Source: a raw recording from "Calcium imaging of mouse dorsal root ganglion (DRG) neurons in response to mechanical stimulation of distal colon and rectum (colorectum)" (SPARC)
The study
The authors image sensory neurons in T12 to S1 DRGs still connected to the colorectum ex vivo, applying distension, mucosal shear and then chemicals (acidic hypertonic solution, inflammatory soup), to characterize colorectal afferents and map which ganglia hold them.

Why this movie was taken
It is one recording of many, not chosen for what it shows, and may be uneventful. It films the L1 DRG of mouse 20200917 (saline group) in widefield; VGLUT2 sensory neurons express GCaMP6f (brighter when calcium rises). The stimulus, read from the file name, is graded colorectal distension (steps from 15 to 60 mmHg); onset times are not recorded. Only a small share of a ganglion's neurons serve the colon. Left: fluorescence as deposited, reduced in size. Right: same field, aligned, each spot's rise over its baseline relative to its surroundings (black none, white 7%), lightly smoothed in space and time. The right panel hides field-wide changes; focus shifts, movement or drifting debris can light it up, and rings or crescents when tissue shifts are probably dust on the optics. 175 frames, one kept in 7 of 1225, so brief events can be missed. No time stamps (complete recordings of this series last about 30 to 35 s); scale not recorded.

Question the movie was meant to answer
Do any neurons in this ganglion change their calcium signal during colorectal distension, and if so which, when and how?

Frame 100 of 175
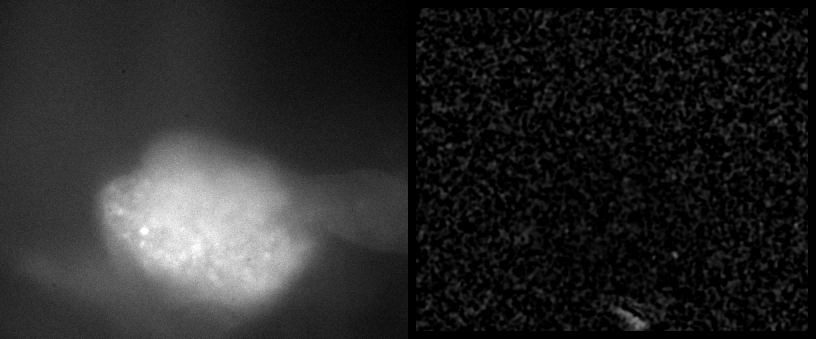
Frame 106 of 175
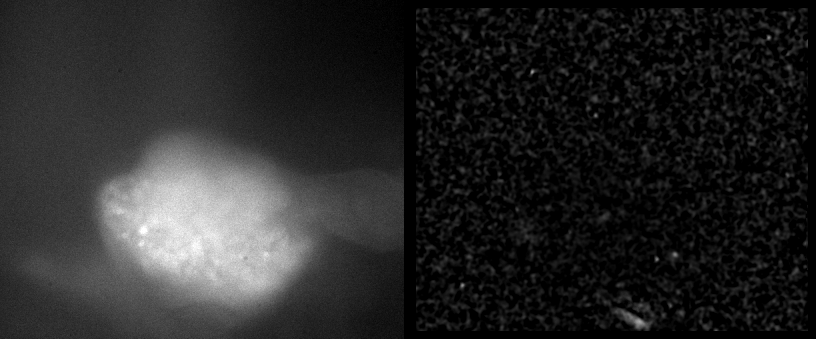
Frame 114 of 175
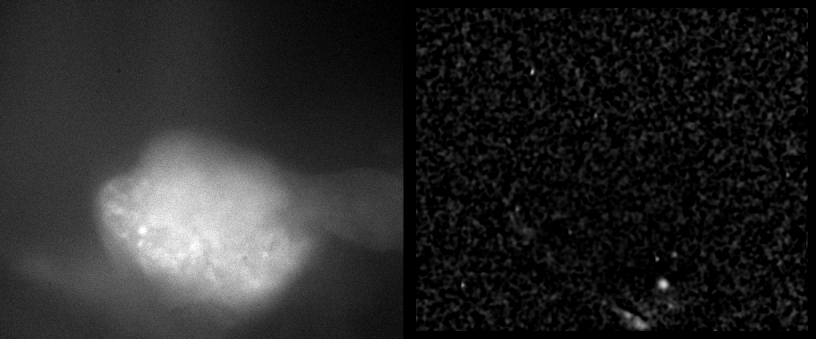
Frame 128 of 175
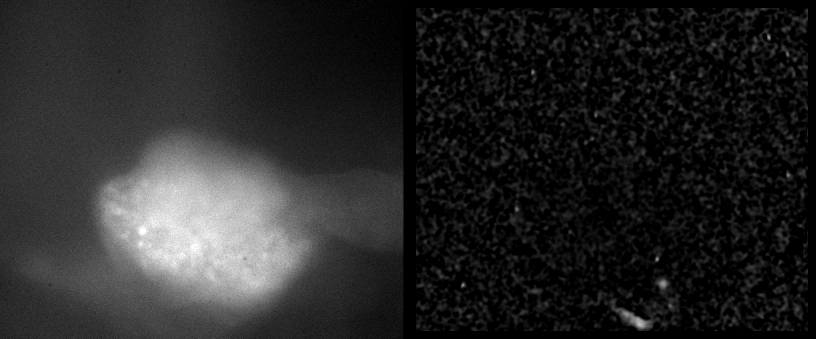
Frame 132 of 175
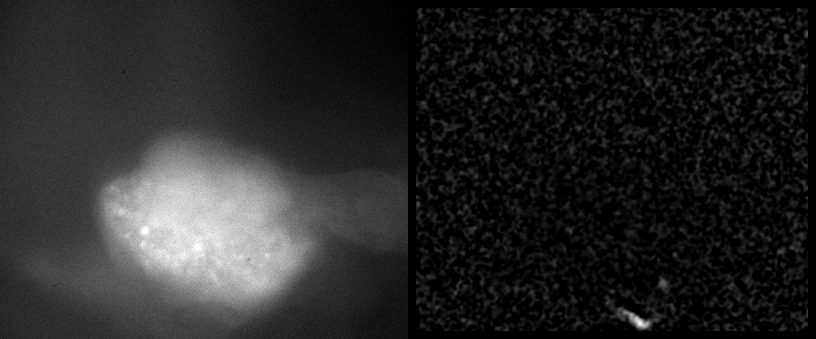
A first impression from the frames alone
A neuron active only during the fourth and farthest pull, with ramp, plateau, sag and fast offset. Seen: the place is at noise through the first three holds. A spot appears by frame 110, is round and bright by 114, near maximum at 120, weaker at 125-130, dim at 132 and almost gone at 135. The tissue holds still during the climb and the sag, so displacement cannot draw this time course. Known: high-threshold visceral afferents fire only near noxious pressures and often adapt to held stretch. Inference: if the pulls mark pressure steps, this cell is a high-threshold, slowly adapting colonic afferent. Direct tugging of the axon, or chance, remains possible with one repeat. The notes say that a spot at about the same place in a sister recording did not follow the largest pull, which lowers confidence.

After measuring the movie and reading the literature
One neuron lights during strongest stretch, once only
One sensory neuron in a mouse ganglion brightened only during the strongest of four colon stretches, but in the one other recording of that ganglion a spot at the same place did not respond to the strongest stretch and lit around the gap after the weakest one, so a dependable response to strong stretch is not shown.

Is one soma near the margin of an L1 ganglion a high-threshold colonic afferent, silent until the strongest stretch? The tests that would decide (repeated 60 mmHg steps at one focus, pressure record, pure tug, full frame rate) cannot be run here, and the one available repeat went against it. The count is one neuron, one event, in one of two recordings.

The event itself is real. The soma rises about 8% over its surround in frames 114-125, while 285 control spots vary by 0.33%. It stays within 0.2% of baseline in three of four holds and averages 4.4% in the fourth. The same rise, 5.6%, is present in raw pixels without registration or the processed panel, so projection or averaging did not create it. Keeping one frame in seven limits only the precision of timing.

Movement reveals four holds, and sensor dust shows pulls of 1.3, 1.9, 2.3 and 3.2 px, the fourth farthest. Calling it 60 mmHg is an inference from that order and the Methods.

Timing links the cell to this step. The signal stays above noise from frame 106, peaks at 118-119 and declines without a true plateau; decay steepens at 131, the release. None of 150 simulated smooth decays broke so sharply. Against this, a straight-line onset falls up to two kept frames before visible movement. Coincidence is not negligible: about 2.4% per event for any step, about 13% across six events.

In the sister recording a blurred spot within 0.5 px of the same place lights at frames 25-46, strongest in the gap after the first step. Its integrated signal then is 893-895 counts against 1195 for the main event, but at step 4 only 73-102 with null SD 58, under a pull at least as large. If it is the same soma, which I infer, it was visible and did not follow the strongest stretch. Other cells here also fire without following steps.

In four movies of other mice no soma was confined to step 4. One L6 spot was silent in two steps, then lit from late in step 3 through step 4. Another L6 neuron showed four humps at the step spacing, so the method finds driven cells.

My judgement: driven by the fourth step in this run, 50%; sporadic burst, 40%; tug, 7%; artefact, 3%. A dependable high-threshold afferent is about 20%, within the first. Cause and threshold are untested. The nearest paper, PMC7991386, already describes high-threshold colorectal afferents in these ganglia, so even the favourable reading is ordinary; what is left is one cell with an unrepeated response.

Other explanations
(1) Sporadic or ongoing burst that fell in step 4, about 40%. FOR: the sister-run event is not step-locked; the central neuron is active for frames 3-90 and two somata light at about 159-175 after all steps; the coincidence is about 13% once the events looked at are allowed for (simple assumptions); background activity in about 10% of control neurons (PMC11017743; in vivo, L4). AGAINST: both edges match; the abrupt break is at release.

(2) Direct tug on the nerve, about 7%. FOR: largest displacement. AGAINST: a pull at least as large in the sister run gave no detectable rise, if it is the same cell.

(3) Optical or processing artefact, about 3%. FOR: dust specks and tissue edges also light in step 4, and a moving bright edge lies nearby. AGAINST: the rise is in raw unregistered pixels, the spot is cell-sized (z 35 against 4-7 for the nearby or known dust specks), sharpness is ordinary.

(4) Two different neurons at one place, which would rescue the high-threshold reading: perhaps 20-25%; overlaps with the explanations above rather than adding to them. The sister plane should still have shown a blurred step-4 signal unless the planes are far apart.

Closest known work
Nearest: PMC7991386 (opened): same laboratory, preparation, indicator and pressures; high-threshold afferents already a class in thoracolumbar ganglia. Left as new: at most one cell with a 60-only response and a failed repeat; the passages read give no single-cell repeat reliability.

PMC6513768 (opened): same assay in L5-S1, 791 afferents, 18.2% high-threshold muscular in L6. Differs: lumbosacral, not L1.

PMC11017743 (opened in passages): background activity in about 10% of neurons in control L4 ganglia in vivo. Differs: somatic ganglion, GCaMP6s; supports rival 1 only.

PMC6971316 (not opened; abstract opening only): splanchnic afferents and noxious pressures, by nerve recording.

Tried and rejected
The first registration (phase correlation) was replaced by plain cross-correlation; a check failed on a library argument. Tissue position alone made the pulls look equal; dust and border tracking corrected this. A single-exponential decay was rejected. Dust, registration and display averaging were rejected as the source. An earlier estimate of "a few percent" for coincidence was too favourable: the calculation gives about 13% for six events and any step; a rigid shift of the event over the step grid gives 9% for any step and 2.8% for step 4. In 20200826_L5 the step-4 spots follow tissue edges, and were not counted as somata. Two searches found no closer case.

